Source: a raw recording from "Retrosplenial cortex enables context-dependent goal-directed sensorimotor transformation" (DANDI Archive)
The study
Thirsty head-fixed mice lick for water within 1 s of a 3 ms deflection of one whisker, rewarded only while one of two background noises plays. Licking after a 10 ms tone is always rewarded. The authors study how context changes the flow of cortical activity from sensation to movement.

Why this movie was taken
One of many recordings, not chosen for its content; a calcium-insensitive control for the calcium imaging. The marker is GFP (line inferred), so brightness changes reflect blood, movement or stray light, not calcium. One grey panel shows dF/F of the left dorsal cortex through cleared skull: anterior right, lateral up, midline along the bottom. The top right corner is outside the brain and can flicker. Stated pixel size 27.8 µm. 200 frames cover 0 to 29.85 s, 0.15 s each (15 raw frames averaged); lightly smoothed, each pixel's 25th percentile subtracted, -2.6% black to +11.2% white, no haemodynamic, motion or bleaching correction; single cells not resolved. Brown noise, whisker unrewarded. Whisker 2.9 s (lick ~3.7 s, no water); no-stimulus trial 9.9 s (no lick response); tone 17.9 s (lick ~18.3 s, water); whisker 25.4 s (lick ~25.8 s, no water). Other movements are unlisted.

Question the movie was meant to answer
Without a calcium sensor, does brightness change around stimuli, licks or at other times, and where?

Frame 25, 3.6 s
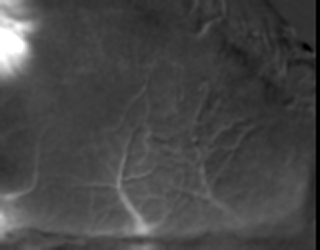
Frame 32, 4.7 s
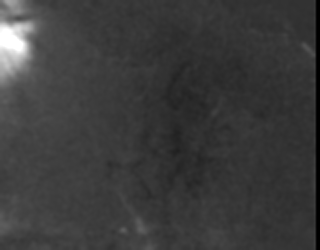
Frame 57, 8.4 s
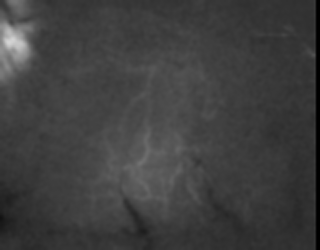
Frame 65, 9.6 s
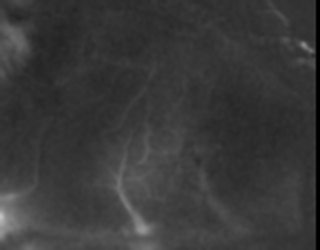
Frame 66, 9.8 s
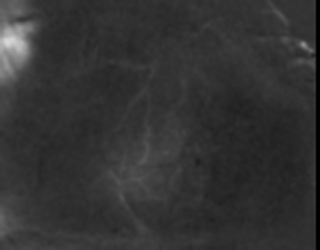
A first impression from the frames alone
The oblique vessel changes in the opposite sense to the arteries and separately from the midline-draining veins. Seen in the frames: part of this vessel is faintly bright at 0.2 to 0.8 s, is a faint light line at 5.1 s while central arteries are dark, is clearly dark at 12.8 to 17.0 s while arteries are bright, and is bright at 28.1 to 29.9 s during and after the last arterial darkening. It stays dark at 15.9 s when the midline veins flash bright. Earlier notes treated only its dark phase. Inference: it may be a vein that takes up volume when arteries narrow and gives it up when they dilate, as a fixed intracranial volume would require, or one whose oxygenation rises after extra arterial flow. Its failure to join the fast surge suggests a different drainage route, perhaps lateral, or a dural location.

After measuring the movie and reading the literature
One brain-surface vessel darkens on its own timetable
Once, in one of two recordings of an awake mouse without a calcium sensor, a branched vessel that is probably a vein darkened along its length within about a second and stayed dark for about six seconds; it barely joined the fast brightening of the midline veins and was not a consistent mirror image of the arteries.

The first reader's opposite relation to arteries fails as stated. Using the upper trunk's clean flank as reference, zero-lag correlation with an artery is -0.13 upper and -0.26 lower in this movie, and -0.22 and 0.01 in the mouse's other session, none significant. After 19 s it is positive in this movie. The mirror image rests mainly on 12-16 s. Tests needed to identify the vessel and its mechanism (angiography, depth, two-colour reflectance, body movement) cannot be run here.

What remains is a real vessel. In a mouse carrying a calcium-insensitive protein, darkening normally means more absorbing blood. The same line is light at some times and dark at others. It belongs to a branching tree, also present in the sister session, so it is probably a vein.

Near 12 s it darkened within about a second and stayed dark for about six, with no listed stimulus or lick. The steps, -0.79 upper and -0.52 lower, exceed nearly all random lines (standard deviation 0.064), though one random line reached -0.59. A shape fit attributes the change to depth of contrast, with under 0.2 pixel of apparent shift. This happened in one of two movies; the sister's largest such step was -0.24. The fall was nearly simultaneous along the vessel and shows no reliable direction.

The upper trunk hardly joined the midline veins' fast surges: in 8 of 8, across two movies, it changed by 0.16 or less while the posterior vein rose 0.30 to 2.32. The lower trunk rose by about 0.33 in 2 of 8, both during movement. The midline veins also darkened slightly at 12 s. Independence is therefore partial.

A delayed link is possible: the vessel lightens about 4 s after arteries darken, in 2 of 3 testable events. Correlations at 3.75 s are -0.51 and -0.51 here, -0.47 and -0.31 in the sister. The delay was chosen afterwards, a search over all lags gives p 0.22 and 0.04, and the artery is clipped at black during its deepest darkening.

Averaging 15 frames could blur timing below 0.15 s but not create a one-second step. Subtracting each pixel's 25th percentile sets what counts as light or dark, but leaves changes over time intact. A 30 s excerpt cannot show how often this happens.

The nearest work opened, PMC11931294, found that draining and meningeal veins behave differently from arteries at locomotion onset. What is left as new is one spontaneous event in one vein. The source passages read report no vessel dynamics. This is a modest case of a known kind.

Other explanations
1. Delayed venous response to earlier arterial flow, by volume or oxygenation (about 20%). FOR: at 3.75 s, r -0.51 (p 0.043) upper and -0.51 (p 0.021) lower in main; in the sister -0.47 (p 0.062) and -0.31 (p 0.11); cross-movie -0.03 and -0.02 at that lag. Lighter after arterial darkening in 2 of 3 testable events. AGAINST: lag chosen afterwards; searched over all lags, p is 0.22 (main) and 0.04 (sister), and positive peaks of 0.34 and 0.52 occur at -6 s. The 5 s event fails (lower 0.02 before, -0.10 after) and the 28 s event has one frame afterwards. The 20-23 s event starts amid movement, and artery A is clipped there. Filters are 488/6 and 525/50 nm; from memory, not checked here, oxygenation effects nearly cancel over these bands.

2. Fixed-volume exchange with arteries (about 5%). FOR: 12-16 s. AGAINST: absent at 5, 6.8-9 and 28 s, positive correlation after 19 s.

3. Dural or skull vessel (about 13%). FOR: dural vessels can differ from pial ones. AGAINST: it branches like a pial vein. Not testable without depth.

4. Movement, focus or display (about 12%). FOR: shape fits show strong movement at frames 128-133 and 175-179 (derivative 1.51 and 0.80), and the posterior-vein centroid measure jumped by about 2 px at 12 s (unreliable when a vessel is faint or changes sign). Focus cannot be measured without raw images. AGAINST: apparent shift at the 12 s step is under 0.2 px, and arteries lightened while it darkened. A ~0.45 Hz ripple in this tree in the sister movie appears at 0.43-0.46 Hz in four of the other five movies, the GCaMP mouse included, so it may be instrumental and is not used.

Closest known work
Nearest: PMC11931294 (passages opened): total haemoglobin falls early in sagittal-sinus draining veins and in meningeal veins at locomotion onset, before the rise in barrel-region vessels. Same: vein classes differ from each other and from arteries in awake mice; our midline veins brighten (less absorption) in similar fashion. Different: locomotion-locked averages. Left as new: one spontaneous, several-second darkening of one vein.
PMC4181491 (opened): most dural vessels constrict while all pial vessels, veins included, dilate during locomotion. Same: vessel class sets the sign. Different: two-photon diameters. It argues against pial veins mirroring arteries.
PMC12119086 (passages opened): blood volume and oxygenation change GFP brightness in cortex. Same: contrast mechanism. Different: about contamination of recordings; no single-vein dynamics in the passages read.

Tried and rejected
Arterial mirror image: no zero-lag relation in either session. Two different vessels for the two signs: centres within 1 px. Displacement as cause of the 12 s step: shape fit. A blood front travelling along the vessel: half-fall times unordered. A 0.45 Hz rhythm specific to this vein: near the same frequency in other animals, dropped. Complete independence from midline veins: dropped, since they darkened slightly at 12 s.

